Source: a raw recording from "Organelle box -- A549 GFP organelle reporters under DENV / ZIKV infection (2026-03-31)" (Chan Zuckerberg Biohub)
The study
Live human A549 lung adenocarcinoma cells, each well carrying one GFP-tagged organelle marker, were imaged in 3D on a spinning-disk confocal every 6 h, either uninfected (two replicate wells) or after adding Dengue or Zika virus. The collection lets organelles and cells be compared between these conditions over time.

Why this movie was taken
It is one uninfected control field (well A1) among 36 fields with this marker: 18 uninfected, 9 Dengue, 9 Zika. Nobody chose it for what it shows. Left panel: GFP-tagged SEC61B, a marker for endoplasmic reticulum, as a maximum projection that may not span the cells' whole depth. Right panel: label-free phase of the same field, one plane, reconstructed from brightfield. There are 4 frames, at 0, 6, 12 and 18 h after the first frame; 0 h is the start of filming, not of infection. Scale 0.352 µm per pixel. GFP is shown with gamma 0.7 and fixed contrast, so the brightest parts can saturate. Bleaching, drift and focus are not corrected. Cells can move, divide or detach unseen between frames. Fields of one well may overlap and are not independent replicates.

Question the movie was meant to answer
Without virus, what do the SEC61B signal, cell shape and cell number do over 18 h, as a baseline for the infected wells?

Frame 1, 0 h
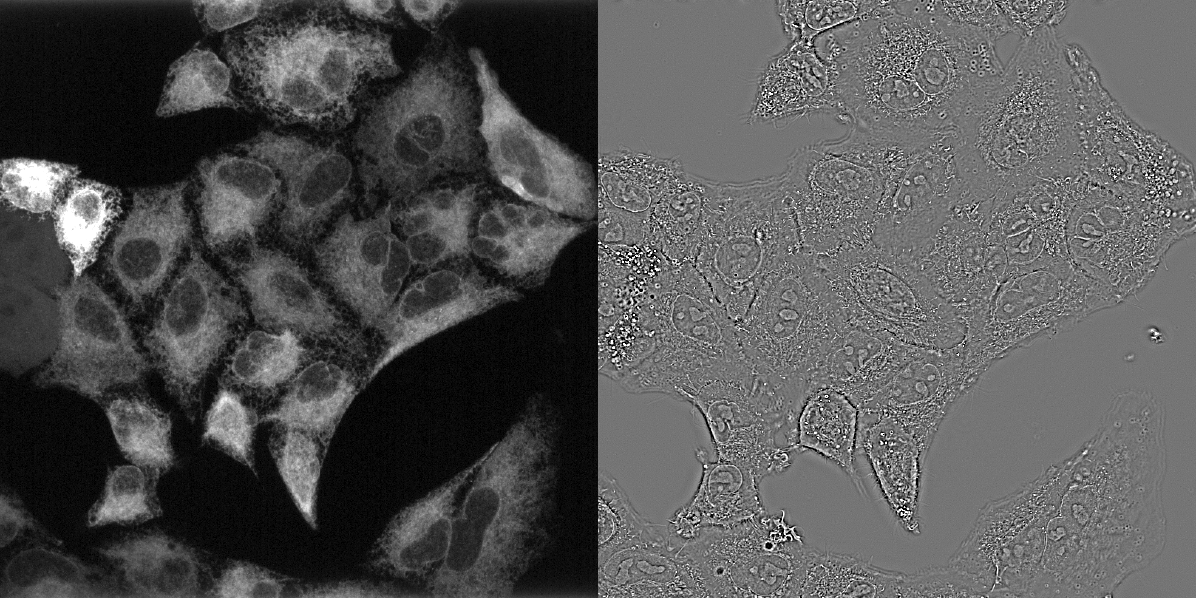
These A549 cells are an epithelial cancer line that grows as adherent islands, and nearly all carry GFP on SEC61B. SEC61B is a tail-anchored subunit of the Sec61 translocon, the channel through which new secretory and membrane proteins enter the endoplasmic reticulum (ER). The marker therefore traces the whole ER, including the nuclear envelope that is continuous with it. Dengue and Zika viruses are known to build their replication compartments from ER membrane, so this uninfected field shows how much the ER varies without virus.

The ER looks intact and normally organised. It outlines the nuclei, packs densely around them and thins into a lacy network at the periphery. Dark lanes separate neighbours where phase shows the cells touching, so their thin margins hold little ER. Several nuclei are lobed or crossed by envelope lines, probably folds. One large cell above the island clearly has two nuclei. The two large nuclei at lower right look similar, but an ER-poor cleft and a two-fold step in marker level separate their cytoplasms, so these are probably two touching cells.

The island is subconfluent, with open substrate over about a quarter of the field and no obvious mitotic cell. Marker level varies widely: two neighbours are partly saturated, while the granule-rich area beside them shows only faint, diffuse signal. That area holds two nuclei and a faint seam, so it is probably two cells that barely express the marker. Small, compact cells at the lower edge look brighter, perhaps because their ER is stacked in a thicker body. Brightness alone therefore cannot indicate infection.

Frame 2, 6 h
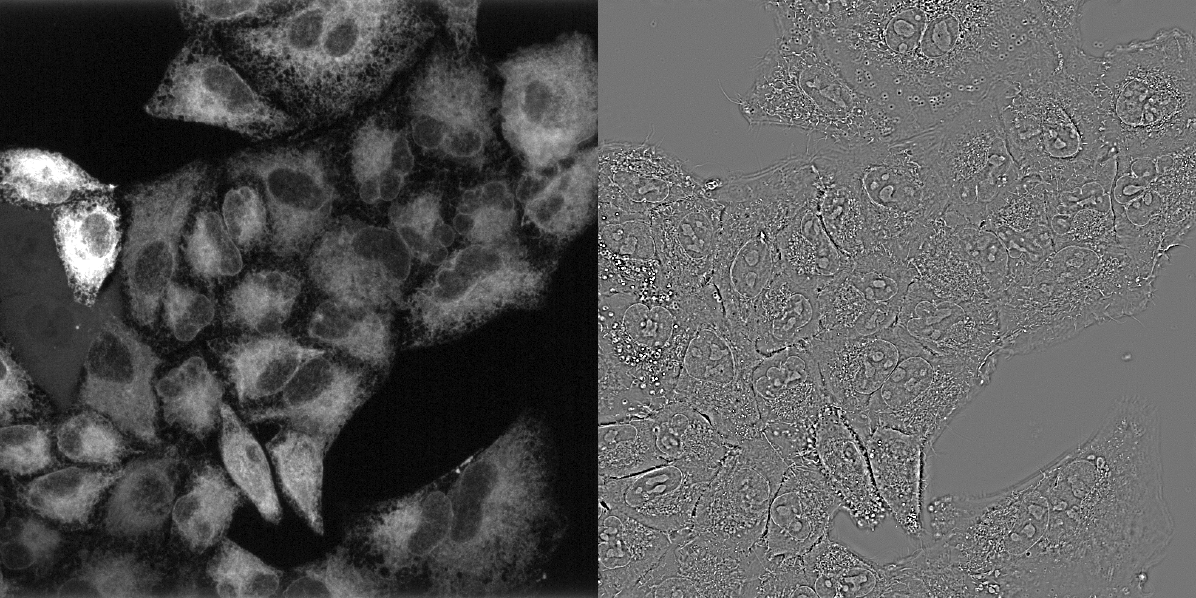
The island is closing its gaps as cells crawl, spread and probably divide, and open substrate falls from about 25% to 16% of the field. The open substrate at the lower left is now packed with cells that touch the main island and the neighbours below. The centre is also more crowded, with more and smaller cell bodies. Some close pairs of similar size could be daughters, but no mitosis was caught, and cells entering from outside the field would also raise the count.

The ER is reshaped with each cell but stays continuous. One compact edge cell has probably become the long spindle now lying beside its neighbour. The lower of the two strong expressers has broadened, so its nucleus and peripheral network are easier to see. In many crowded cells the nucleus sits to one side, with dense ER beside it.

The large cell above the island still has two nuclei in one shared ER, which supports real binucleation. The two nuclei at lower right do not share an ER: the signal is more than three times stronger on one side, so these are more likely two neighbouring cells. The granule-rich area remains faint, with two nuclei and a seam between them, so low marker level persists in probably two cells. Lobed nuclei and eccentric ER therefore occur without virus.

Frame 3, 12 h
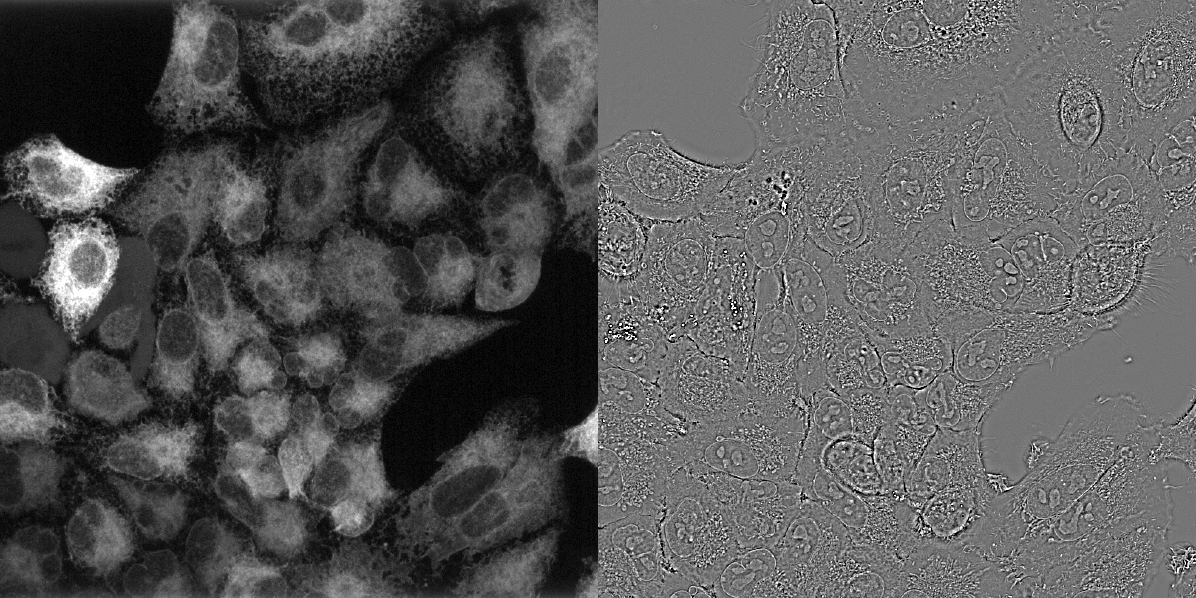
The A549 cells are dividing as they fill the open substrate, and two are caught in mitosis. One at the free edge has rounded up, with retraction fibres radiating from its margin in phase. SEC61B surrounds a central band, about 4 µm wide, where its signal falls to less than half. In other mitotic cells the ER is kept out of the spindle region in this way [PMC9066052], so this cell is probably in prometaphase or metaphase. A second cell, beside the strong expressers, is rounded with only faint, smooth signal, crossed by a narrow darker bar that fits a metaphase plate seen edge-on.

The island is now close to a continuous sheet, with about 9% of the field open. The notch below the spindle cells has closed, and a front of cells has narrowed the larger gap toward the two large cells at lower right. A bright cell also reaches in from outside the field, so immigration contributes. Both spindles are gone as such; compact, bright cells now sit in that crowd, but six hours is too long to trace them. A phase boundary between the two large lower-right nuclei supports two cells.

In crowded cells, dense ER lies beside lobed nuclei, probably because there is less room to spread. The lower strong expresser shows a clearer peripheral network. The faint signal around it now forms three smooth, sharp-edged cells without a network, including the mitotic one, so these probably lack the marker and show autofluorescence or untargeted GFP.

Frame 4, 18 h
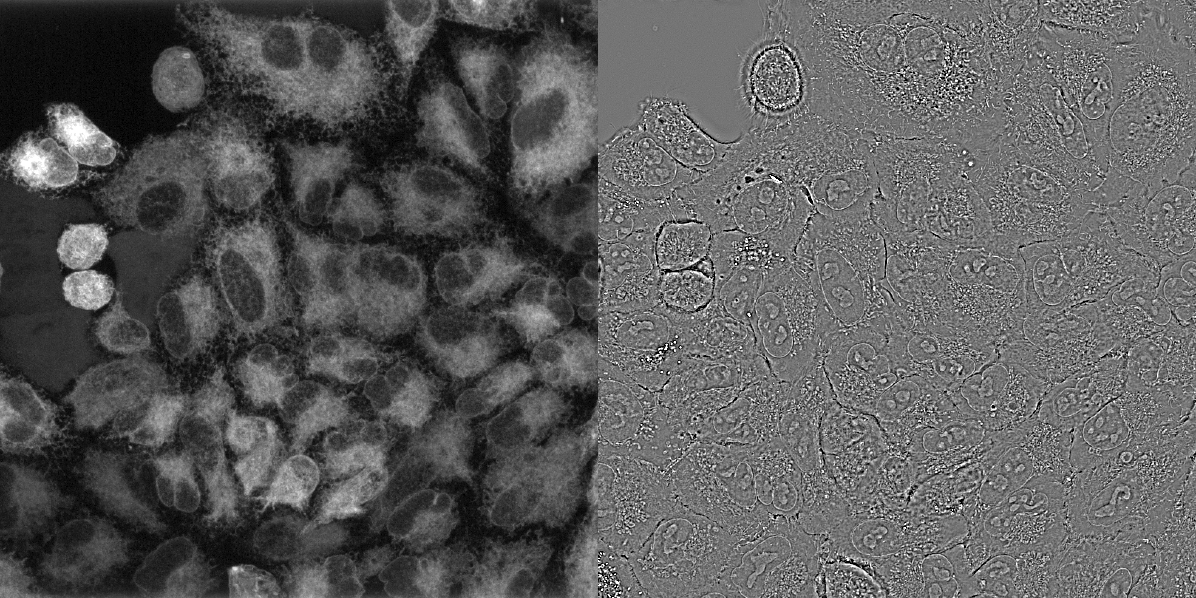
The A549 cells are proliferating as the sheet closes, and each strong SEC61B expresser has now probably divided. The lower one is replaced by two compact, rounded cells of equal size, pressed together in phase. Neither shows a clear nuclear outline, so they have probably just separated, and ER in the rounded bodies may hide the reforming envelopes. The upper one is replaced by two bright, flatter cells with side-by-side nuclei and dense ER, probably daughters further along in respreading. Both pairs stay far brighter than their neighbours, so high marker level seems to be inherited with the divided ER.

The faint cell that held a metaphase-like bar has probably divided too. Two similar nuclei now lie there on an axis across the former bar, as daughters would. The faint areas together show about four nuclei instead of three cells, all without an ER network, which supports a stably non-expressing lineage that still divides.

A rounded cell with short fibres now sits where the neighbour of the binucleate cell was, so that neighbour has probably rounded up. Its ER is diffuse, with no visible nucleus or clear ER-free zone, so it is probably mitotic, though detachment is possible. The rounded edge cell seen before cannot be traced.

Cells have filled the large lower-right gap, leaving only the upper-left substrate open, about 4% of the field. Compact, dense ER and lobed nuclei thus occur in uninfected cells.

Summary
A549 cells grow as an adherent epithelial sheet, and GFP-SEC61B marks their ER, including the nuclear envelope. At 0 h the cells form a subconfluent island, with ER dense around the nuclei and thinning to a peripheral network. By 6 h they have filled the lower-left gap, and by 12 h they are encroaching on the lower-right one, which is closed by 18 h. Open substrate falls from about 25% of the field to 16%, 9% and 4%. Crawling, spreading and division drive this closure, and at least one cell enters from outside the field.

The ER changes with cell shape. It spreads as lace in broad cells and forms dense, often one-sided bodies in crowded ones. Two rounded cells at 12 h are probably in mitosis: one keeps SEC61B out of a central band, and a faint, non-expressing one carries a dark plate-like bar. The two strong expressers remain single through 12 h, and each is replaced by a close pair at 18 h. The faint mitotic cell is followed by two nuclei on the expected axis. Intervals of six hours break most other lineages.

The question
The movie answers this partly. Cell number rises, by rough eye count from a little over 30 to about 60, but the shares of division and immigration cannot be measured. Cells become more crowded and generally more compact, while some large ones stay spread. SEC61B keeps its envelope and network pattern in most interphase cells, and its typical level within cells stays within a few percent over 18 h. The strongest expressers look less saturated with time, which spreading, division or bleaching could cause. Uninfected cells can therefore show dense eccentric ER, lobed nuclei, rounding and very uneven marker levels. Two other uninfected fields never saturate. One Dengue field develops compact, saturated patches beside many nuclei at 12 and 18 h, unlike the dense ER here. A few fields cannot set the normal range or prove what virus changes.

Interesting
1. The two neighbouring strong expressers apparently divide within the same interval (12–18 h), and both pairs stay bright. The parents could be sisters with similar cycle timing and a heritable expression level. Division is likely, sisterhood a guess. Imaging every 10 minutes with a DNA marker, plus lineage tracking, would test both.

2. The large upper cell apparently keeps two nuclei through 18 h without dividing. It may be a tetraploid cell arrested after failed cytokinesis, or simply slow-cycling. Binucleation is fairly certain, arrest is not. The paired large nuclei at lower right are probably two touching cells, since their ER differs in level and phase shows a boundary, so adjacent nuclei alone do not prove binucleation. A membrane marker, DNA content, p21 staining and longer tracking would help.

3. Several nuclei are deeply lobed from 0 h, before the densest crowding. Crowding therefore cannot be the whole cause, and earlier mitotic errors or a weak lamina could contribute. The shapes are clear, the cause unknown. Lamin and DNA imaging in 3D, at controlled densities, would separate folds from multiple nuclei and test crowding.

